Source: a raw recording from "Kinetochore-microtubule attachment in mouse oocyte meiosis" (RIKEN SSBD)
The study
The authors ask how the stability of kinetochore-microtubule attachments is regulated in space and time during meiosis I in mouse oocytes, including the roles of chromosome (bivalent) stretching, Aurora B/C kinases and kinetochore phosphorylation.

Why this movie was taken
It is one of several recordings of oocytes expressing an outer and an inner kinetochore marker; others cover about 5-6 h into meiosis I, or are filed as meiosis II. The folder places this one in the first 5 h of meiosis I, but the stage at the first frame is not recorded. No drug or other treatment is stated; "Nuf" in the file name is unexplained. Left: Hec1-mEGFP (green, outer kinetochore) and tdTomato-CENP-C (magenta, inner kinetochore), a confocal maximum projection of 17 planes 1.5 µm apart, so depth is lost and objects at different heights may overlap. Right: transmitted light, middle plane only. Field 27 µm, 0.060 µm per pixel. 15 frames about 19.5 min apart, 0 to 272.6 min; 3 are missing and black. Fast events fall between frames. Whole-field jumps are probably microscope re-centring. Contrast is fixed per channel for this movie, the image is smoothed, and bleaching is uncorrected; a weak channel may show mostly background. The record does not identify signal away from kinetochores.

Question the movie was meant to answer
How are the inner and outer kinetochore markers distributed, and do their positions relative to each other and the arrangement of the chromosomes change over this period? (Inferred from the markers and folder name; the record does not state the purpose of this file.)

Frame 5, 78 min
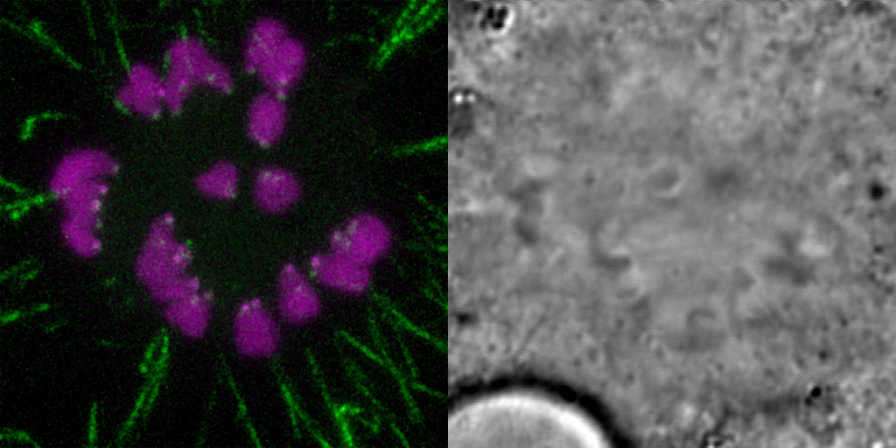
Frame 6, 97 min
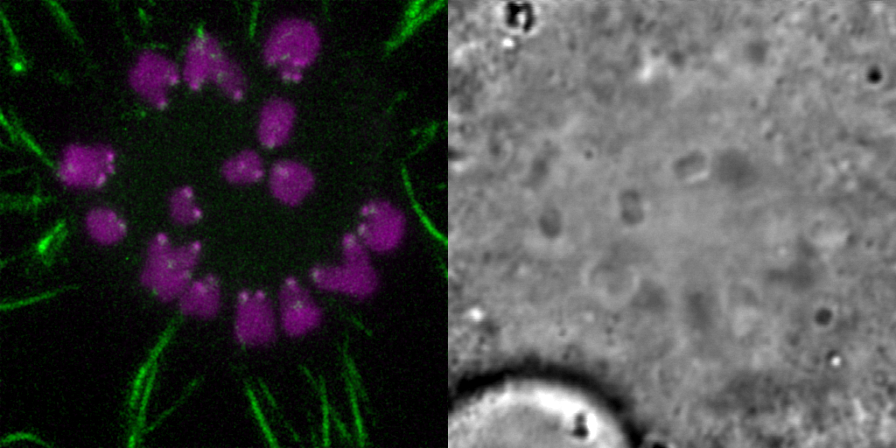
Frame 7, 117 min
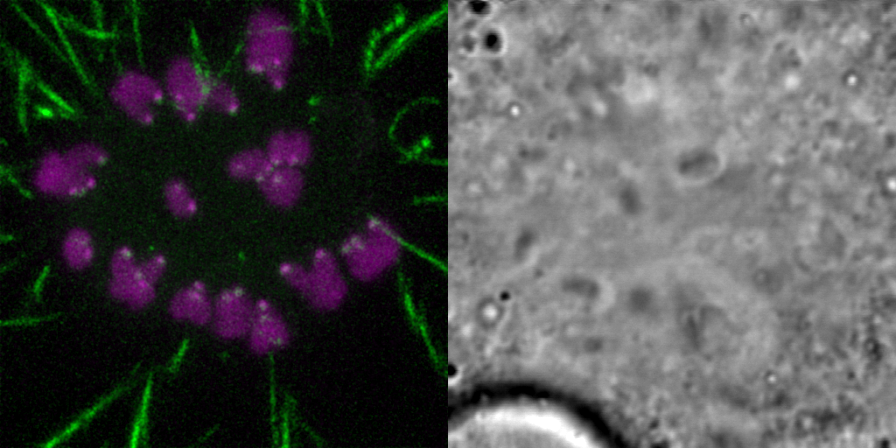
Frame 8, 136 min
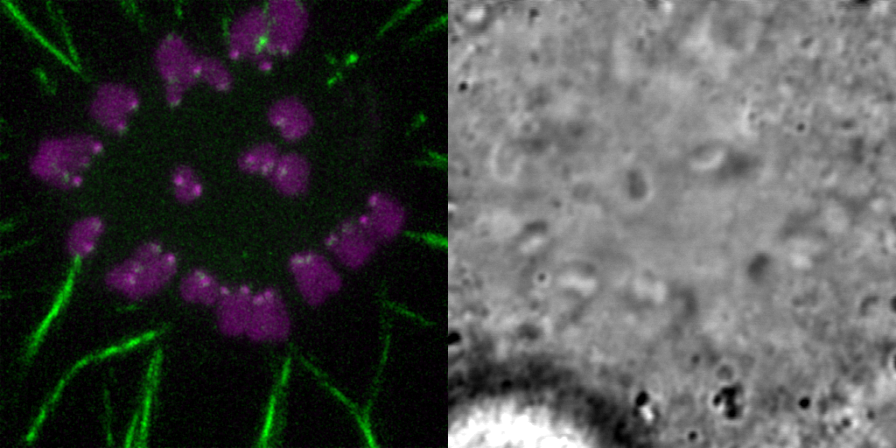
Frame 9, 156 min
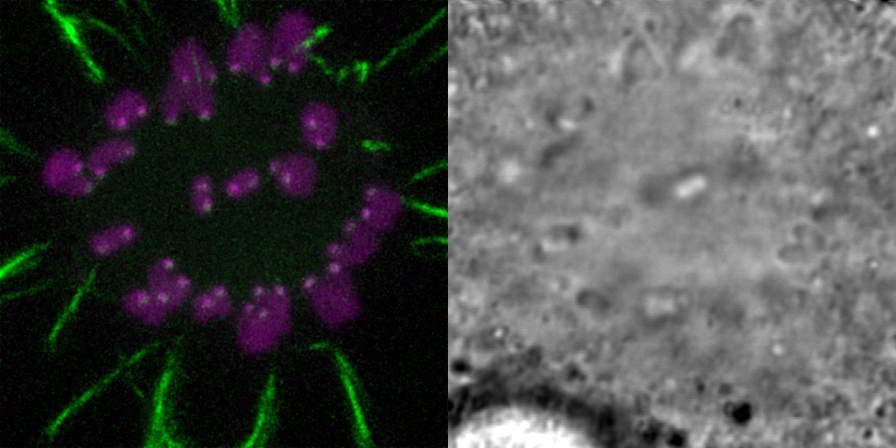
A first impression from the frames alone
Hec1 filaments are kept out of the future spindle region. Seen: most filaments end at or just outside the outermost chromosomes from 78 min on, and the interior shows only a smooth Hec1 haze even though Hec1 puncta are resolved there. The smooth zone in transmitted light covers a similar region. Inference: a boundary such as membranes around the spindle, a dense microtubule mass, or high local kinase activity that removes Hec1 from fibres could exclude them. If the filaments are microtubules, two populations with very different Hec1 binding would coexist a few micrometres apart.

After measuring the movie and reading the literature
Cytoplasmic Hec1 fibres stop near the chromosome zone
In one mouse egg cell carrying fluorescent Hec1, a kinetochore protein, bright Hec1 fibres were nearly absent from the round region holding the chromosomes in 9 of 10 images, but this held clearly in only 2 of 4 comparable cells.

The tests that would explain this finding could not be run: there is no microtubule or membrane label, no kinase inhibition and no single optical plane. In addition, one of three sister early recordings goes against a general rule. What follows is a description of four oocytes.

In the main cell, from 78 min, the chromosomes form an open belt filled with a weak, smooth Hec1 haze, while bright Hec1 fibres radiate outside. Deep inside the haze, filament was below a fifth of an even spread in 9 of 10 frames: 10.4 um in total against 179 um expected. Pasted real filaments were found there in 46 of 60 trials. Fibre density rises over about 3-4 um as haze falls, and inner ends lie a median 1-2.8 um outside the edge. So the first reader's observation holds for this cell, with some overlap at the rim in frames 7, 10 and 12.

In the sister cells, L15 agrees (0.17; 4 of 6 frames), L25 is weak (0.41; 1 of 5) and L4 does not show it (0.87; 0 of 3), with long fibres among resolved chromosomes. The 5 h and meiosis II movies hold too few fibres to judge.

Could the projection have made it? A projection adds fibres lying flat above or below, which works against a hole, but shortens fibres seen end-on and omits those outside the stack. Simulation gives 0.22-0.47 for a spherical hole with random fibres in a 24 um stack, and 0.01-0.11 with radial fibres; the observed 0.06 fits the radial case. A thinner effective depth (18 um) with random fibres also gives low values, 0.01-0.23. Thus a filament-poor region is needed in each case modelled, but its shape in depth is unknown. Rods over the spindle in sister movies may be above or below it.

For cause, physical exclusion by the spindle and its surrounding membranes is my first choice at about 40%; layers of ER-like vesicles and mitochondria around this spindle are published. The hole may also be inherited from the nucleus, which is filament-poor in early frames. Local kinase activity is possible, since phosphorylation weakens Hec1 binding, but L4 argues against a simple form. Measurements against a firm boundary include the gradual transmitted-light texture, the undecided tip test during a 1.2 um contraction, and an earlier shuffle test with a poorer contour that was mostly not significant.

The source abstract is silent and the paper was not available. Fibres are 6-10 times brighter than the haze, but whether they are microtubules is untested. It is a real but variable pattern of modest interest, probably linked to exogenous Hec1.

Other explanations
1) Inherited nuclear space, about 20%: the hole is the former nucleus, already poor in filaments before or near breakdown (L25 frames 1-2, L4 frames 1 and 3), and fibres simply have not entered. For: needs no active barrier. Against: fibres lie across the chromosome area at frame 4 in L25 and L4 and later clear (partly in L4). This overlaps with physical exclusion. 2) Local loss of Hec1 from fibres by Aurora or other kinases, about 15%: phosphorylation lowers affinity (review); against, bright fibres among L4 chromosomes. Untested. 3) Fibres near the spindle are dismantled or absorbed and the rest captured radially, about 20%: total filament falls with time and orientation is radial; 19.5 min sampling cannot follow a fibre. 4) Not microtubules (Hec1 assemblies or another cytoskeleton), about 20%, compatible with all the above: straight rods persist when the spindle is dim. 5) Pure projection or detection artefact, about 5%.

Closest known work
Nearest opened: PMC6959240 (passages): ER-like vesicles around the mouse MI spindle, mitochondria outside them. Same: layered spindle surroundings. Differs: no Hec1 fibres and, in the passages read, no microtubule exclusion. What is left as new: only the description that Hec1-mEGFP fibres are scarce in the chromosome region in 2 of 4 early oocytes. Also opened in passages: PMC7253481 and PMC12214816, NDC80/NUF2 in mouse oocytes, at kinetochores, no cytoplasmic fibres mentioned there; PMC7054225, phosphorylation weakens Hec1-microtubule binding; PMC3659288, Hec1 in mouse oocytes, no such fibres mentioned; PMC5674873, opened with no match. Abstract only: PMC11222656, tubulin concentrates in nuclear volume in C. elegans oocytes.

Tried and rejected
Convex hull with ridge filter: counted kinetochores and noise. Half-maximum contour and shuffle test: contour followed filaments; mostly non-significant. Replaced by an ellipse fit with filaments masked, chosen after seeing the failures. Tip tracking: undecided. Transmitted-light edge: gradual. Earlier statements that fibres are 5-13 times brighter than haze, and that the projection can only add filaments, are corrected here: 6-10 times, and end-on or out-of-stack fibres can be lost.

